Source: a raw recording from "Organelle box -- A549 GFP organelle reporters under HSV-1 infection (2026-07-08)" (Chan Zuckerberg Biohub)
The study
Live A549 human lung adenocarcinoma cells, each well carrying one GFP-tagged organelle marker, are left uninfected or infected with mCherry-tagged herpes simplex virus 1 (HSV-1) at MOI 3 and imaged on a spinning-disk confocal every 3 h.

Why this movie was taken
It is one of 32 infected fields (wells B2, C2) filmed with this marker, beside 18 uninfected control fields (A2, D2); nobody chose it for what it shows. Four panels show one field. Top left: GFP-tagged TOMM20, a marker of the mitochondrial outer membrane, as a maximum projection that may not span the cells' whole depth. Top right: label-free phase, one plane. Bottom left: the virus's mCherry, which fills infected cells, one plane. Bottom right: Hoechst (DNA), one plane. There are 7 frames, at 0, 3, 6, 9, 12, 15 and 18 h after virus was added; 0.351 µm per pixel. Fluorescence is shown at gamma 0.7 with fixed contrast, and the brightest parts can saturate. Bleaching, drift and focus are not corrected. Cells can move, divide or detach unseen between frames.

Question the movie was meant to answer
Do the mitochondrial marker, cell shape, nuclei and viral mCherry signal change over 18 h after virus is added, and if so, when and in which cells?

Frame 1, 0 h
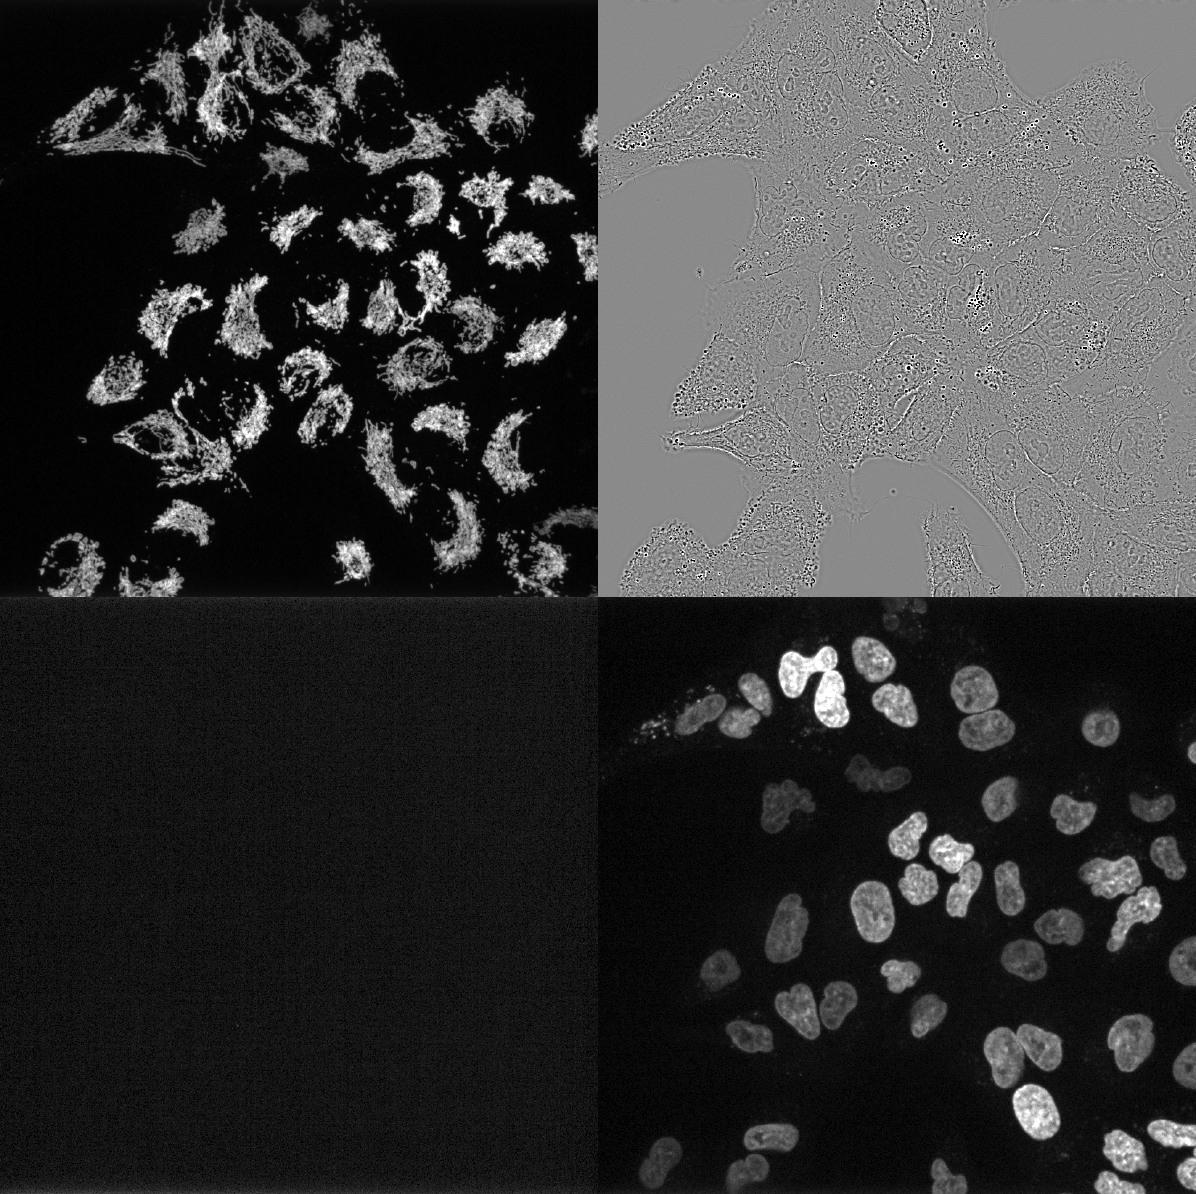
A549 cells, a lung epithelial tumour line, are growing here as a flat patch with free edges, and every cell is about to meet HSV-1. TOMM20 sits in the mitochondrial outer membrane as part of the protein-import gate, so its GFP tag outlines the mitochondria. These organelles normally fuse, divide and travel on microtubules, which sets their shape and position.

From other work, HSV-1 capsids also ride microtubules to the nucleus, where the viral genome is transcribed and copied in compartments that push host chromatin aside. The experiment asks whether mitochondria, nuclei and cell shape change as that programme runs, with mCherry reporting which cells express viral genes.

At 0 h the cells look uninfected: no mCherry rises above background, as expected before viral protein has been made, though this cannot tell us which cells have virus bound. Mitochondria form threads and short rods, often massed in a crescent on one side of the nucleus and reaching outward in spread edge cells. Phase shows flat, adherent cells, some packed with granules, probably lipid droplets or other vesicles. Nuclei carry textured chromatin with darker areas that are probably nucleoli. Several are already lobed and Hoechst intensity varies widely, so neither feature alone can later be credited to the virus.

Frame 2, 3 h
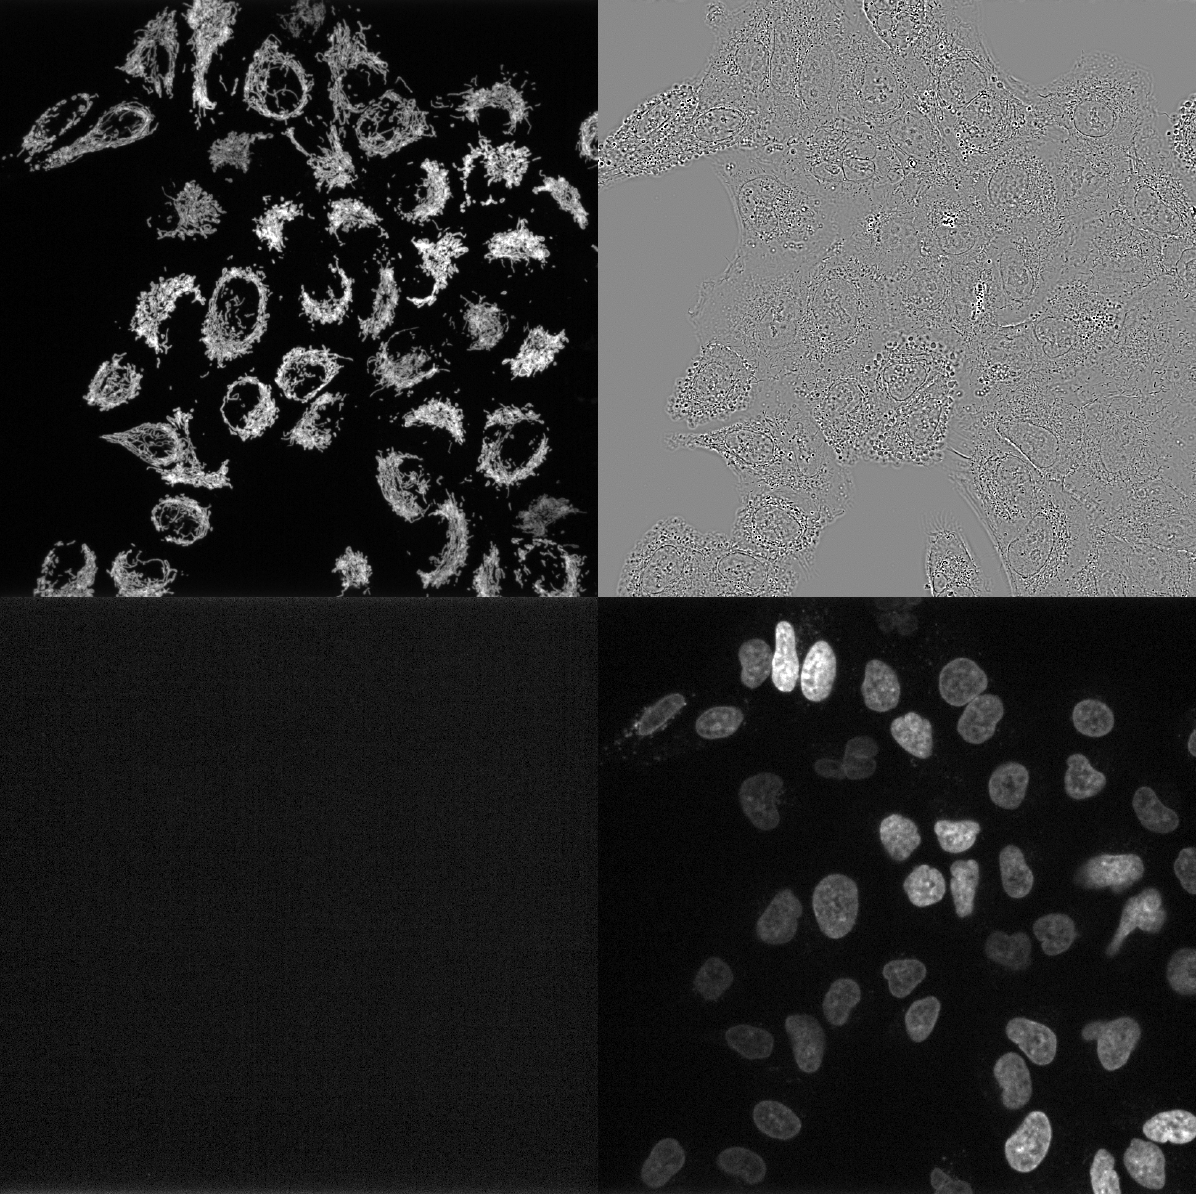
The cells are still silent for viral mCherry at 3 h, and what has changed looks like ordinary cell dynamics rather than infection. In a few cells the mitochondria that formed a one-sided crescent or mass now encircle the nucleus as a ring of longer threads, while most neighbours keep their crescents. Motor-driven transport along microtubules, with some fusion, is probably responsible; 3 h is ample time for either. Uninfected A549 cells also hold rings and crescents side by side in these hours, so the ring does not report the virus.

Many nuclei have also become smoother: deeply lobed ones near the patch's upper left are now rounded or bean-shaped, and clearly indented nuclei fall from about a quarter to about a tenth of those measured. Forces denting the envelope may have eased. Indented nuclei are common in uninfected fields too, and their share wanders from frame to frame, so this may also be unrelated to infection. Chromatin looks less coarsely speckled in places, though a focus shift could soften it.

From other work, HSV-1 genes can be expressed about 1 h after infection (PMC5671993), so early infection is possible, but nothing here yet distinguishes these cells from uninfected ones. The patch remains attached and spread.

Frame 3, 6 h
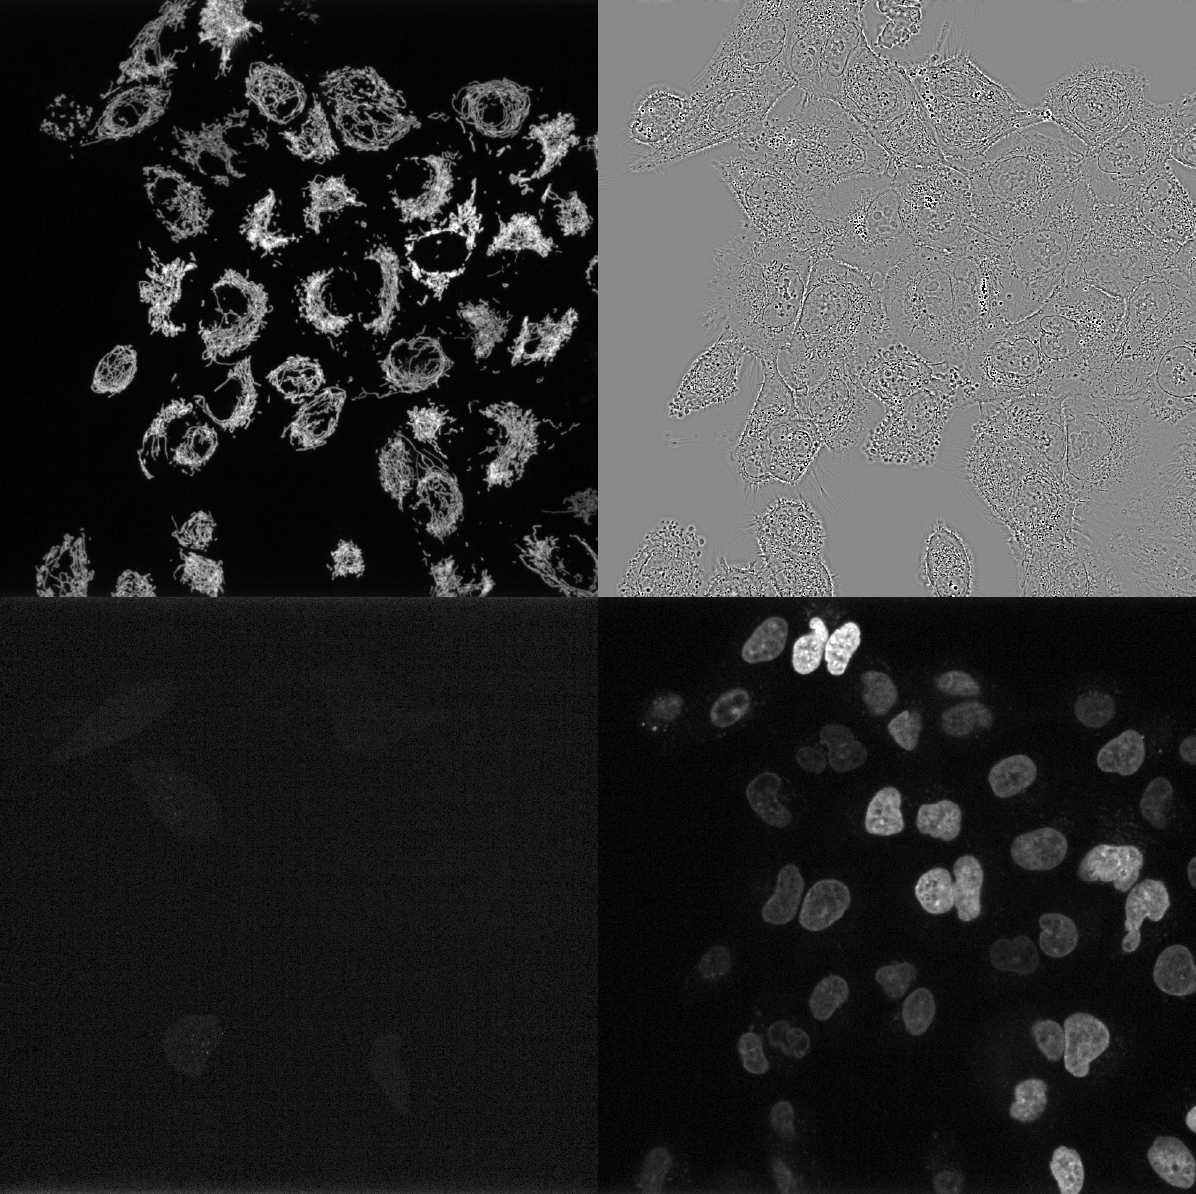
HSV-1 gene expression has now become detectable: viral mCherry rises faintly in about six cells scattered from the upper-left edge across the top to the lower part of the patch, while most stay at background. At MOI 3 most cells should receive virus, so the silent ones are probably slower or below detection rather than spared; onset can differ by more than 3 h between cells in one culture (PMC5671993).

In three of the mCherry-positive cells, the nuclei now have a relatively dim interior with darker hollows or a brighter rim. That fits growing replication compartments pushing host chromatin aside, but some hollows could be nucleoli, and one optical plane cannot settle it.

Mitochondria have lengthened across the patch. Their connected threads average about 12 µm, up from about 9 µm at 0 h, while uninfected fields stay near 8 µm. Other work reports such elongation as HSV-1 infection progresses (PMC11045090, PMC9262197). mCherry-positive and -negative cells share it, so it may begin before the reporter is visible. Rings or baskets also occur in both groups and in uninfected cells.

At the far-left tip, one cell has rounded and its mitochondria have broken into dots. It carries faint mCherry, so it is already infected, though stress may add to its rounding.

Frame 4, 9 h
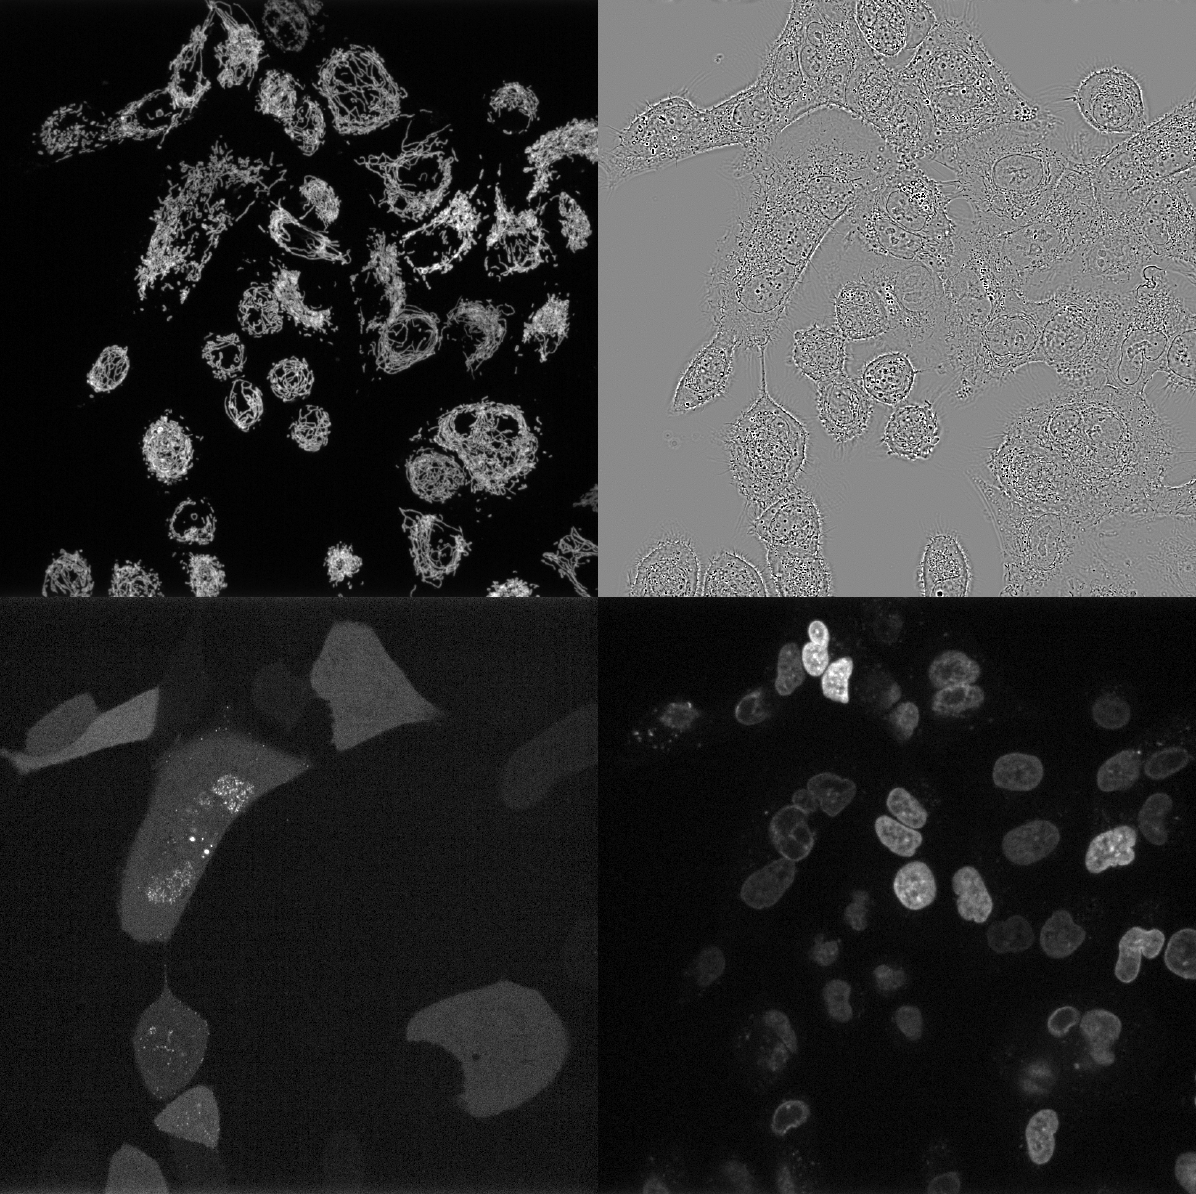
The infection has moved into strong viral gene expression, and infected cells are now probably fusing. mCherry has climbed well above its 6 h level in roughly ten bodies. In the upper-left one it fills a single outline with at least three nuclei, evenly and without clear internal borders, and short mitochondria spread between them. At 6 h these nuclei lay in separate cells, only one of them mCherry-positive, so fusion is likely although the merging itself fell between frames. The large lower-right body looks similar. HSV-1 glycoproteins can drive such fusion. mCherry puncta cluster over two of the upper-left nuclei; they could be viral assemblies or aggregates.

Several nuclei in positive cells are now dim rims around dark hollows, which strengthens the replication-compartment reading.

Central cells have retracted, opening bare substrate, whereas uninfected patches are still spreading and closing their gaps at this hour. Five cells became small round bodies with basket-like mitochondria, yet lack clear mCherry, so rounding does not simply track reporter level. A positive cell below keeps a thin tether to the upper-left body. Mitochondria outside the syncytium remain mostly long threads, still longer than at 0 h.

The far-left cell that had rounded has re-spread, and its mCherry has strengthened, so its rounding was not death.

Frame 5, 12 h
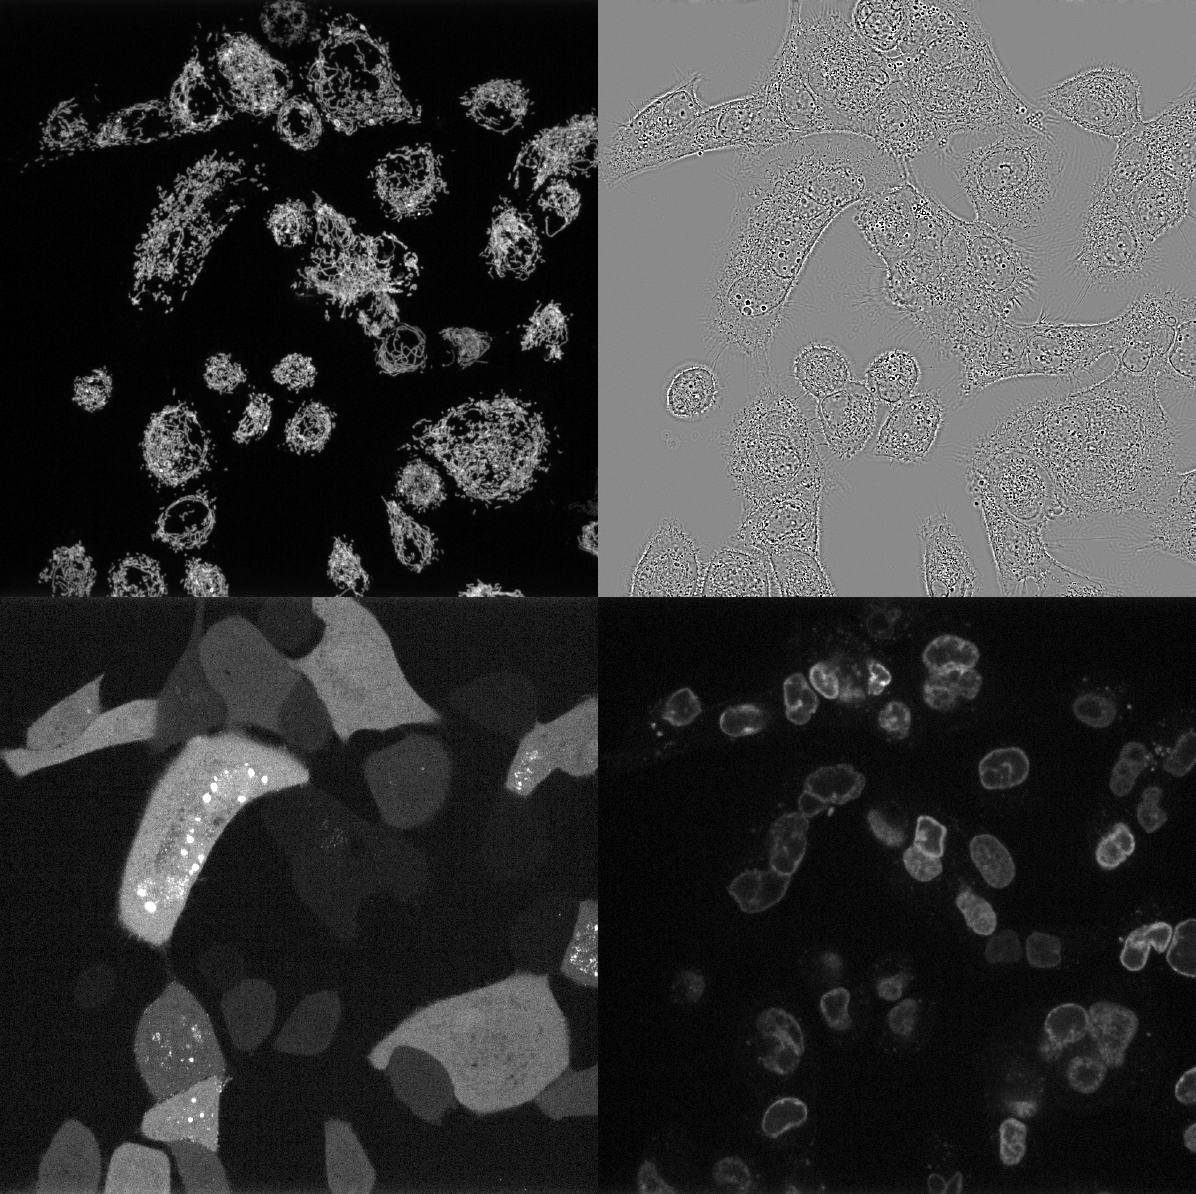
Viral gene expression has spread to most of the patch, with mCherry now in over twenty bodies at graded levels, as expected if cells entered the programme at different times. Early expressers are brightest. Sharp steps in mCherry between touching cells, such as the dim cell in the notch of the large lower-right body, show that many membranes remain separate.

Central cells have drawn together into a compact mass with retraction fibres. One faint, even mCherry outline covers several nuclei there, and tangled mitochondria pool between them, so another fusion is likely, though a nucleus at its upper edge keeps its own separate mitochondrial cluster and may belong to an unfused cell. In the upper-left syncytium, small puncta have given way to large bodies over and alongside the nuclei, probably aggregates or lysosomes.

Nuclei that were bright and textured near the top are now hollow rims, extending the replication-compartment pattern to later expressers. Mitochondria are short in the syncytium and other strong expressers but still threaded in the faintest cells, so shortening goes with advanced expression.

At least two of the cells that had rounded now express mCherry and have partly re-spread, so they were probably already infected when they rounded.

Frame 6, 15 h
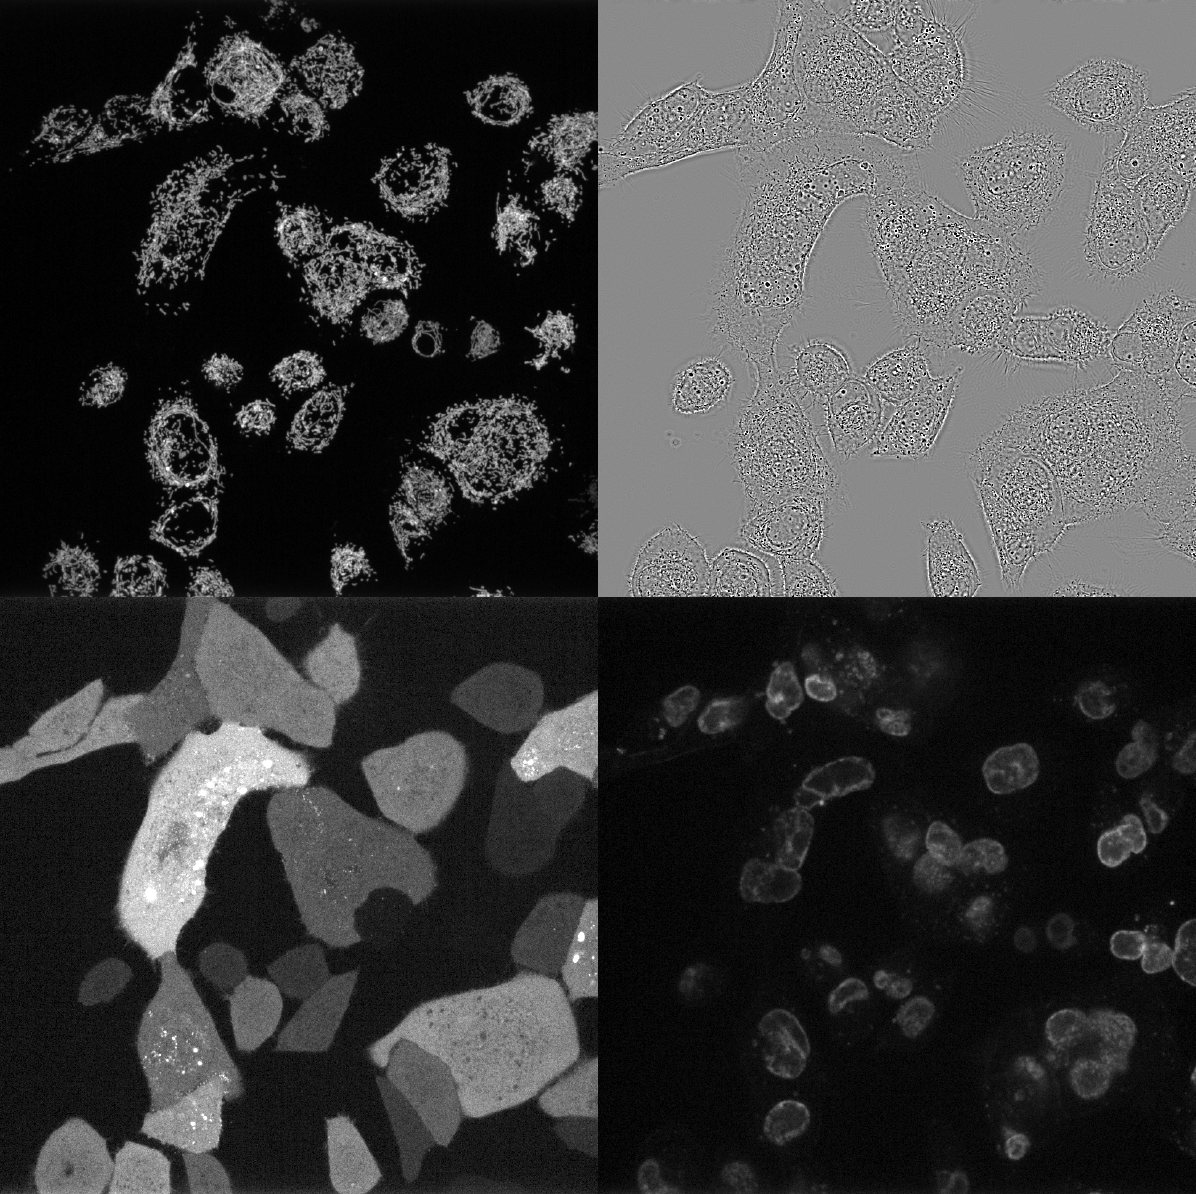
Late viral gene expression is catching up across the patch, so cells differ more in timing than in whether they become infected. The central syncytium, barely above background at 12 h, now has clear, even mCherry around a tight cluster of nuclei, which supports fusion for most of it. One nucleus at its upper edge still has its own mitochondrial cluster, set off by an arc of mCherry puncta, so that cell may remain separate. The rounded cells below have all become positive, and some have re-spread, so their rounding was not terminal. A cell in the syncytium's notch is only just positive and two small neighbours are at or near background, so they are probably lagging.

At the top, two neighbouring cells whose mCherry differed at 12 h have now reached the same level. The smaller keeps a distinct nucleus and mitochondrial cluster, so matched expression explains this as well as fusion does. The bright spread cell beside them has apparently retracted, leaving fibres and a smaller positive body, as expected if adhesion is weakening. Sharp mCherry steps persist below the upper-left syncytium and at the lower-right notch, so contact alone does not cause fusion.

Central mitochondria have shifted from a tangled pool to short-element baskets around the nuclei, probably as the shared cytoskeleton reorganises. Rim-like nuclei persist.

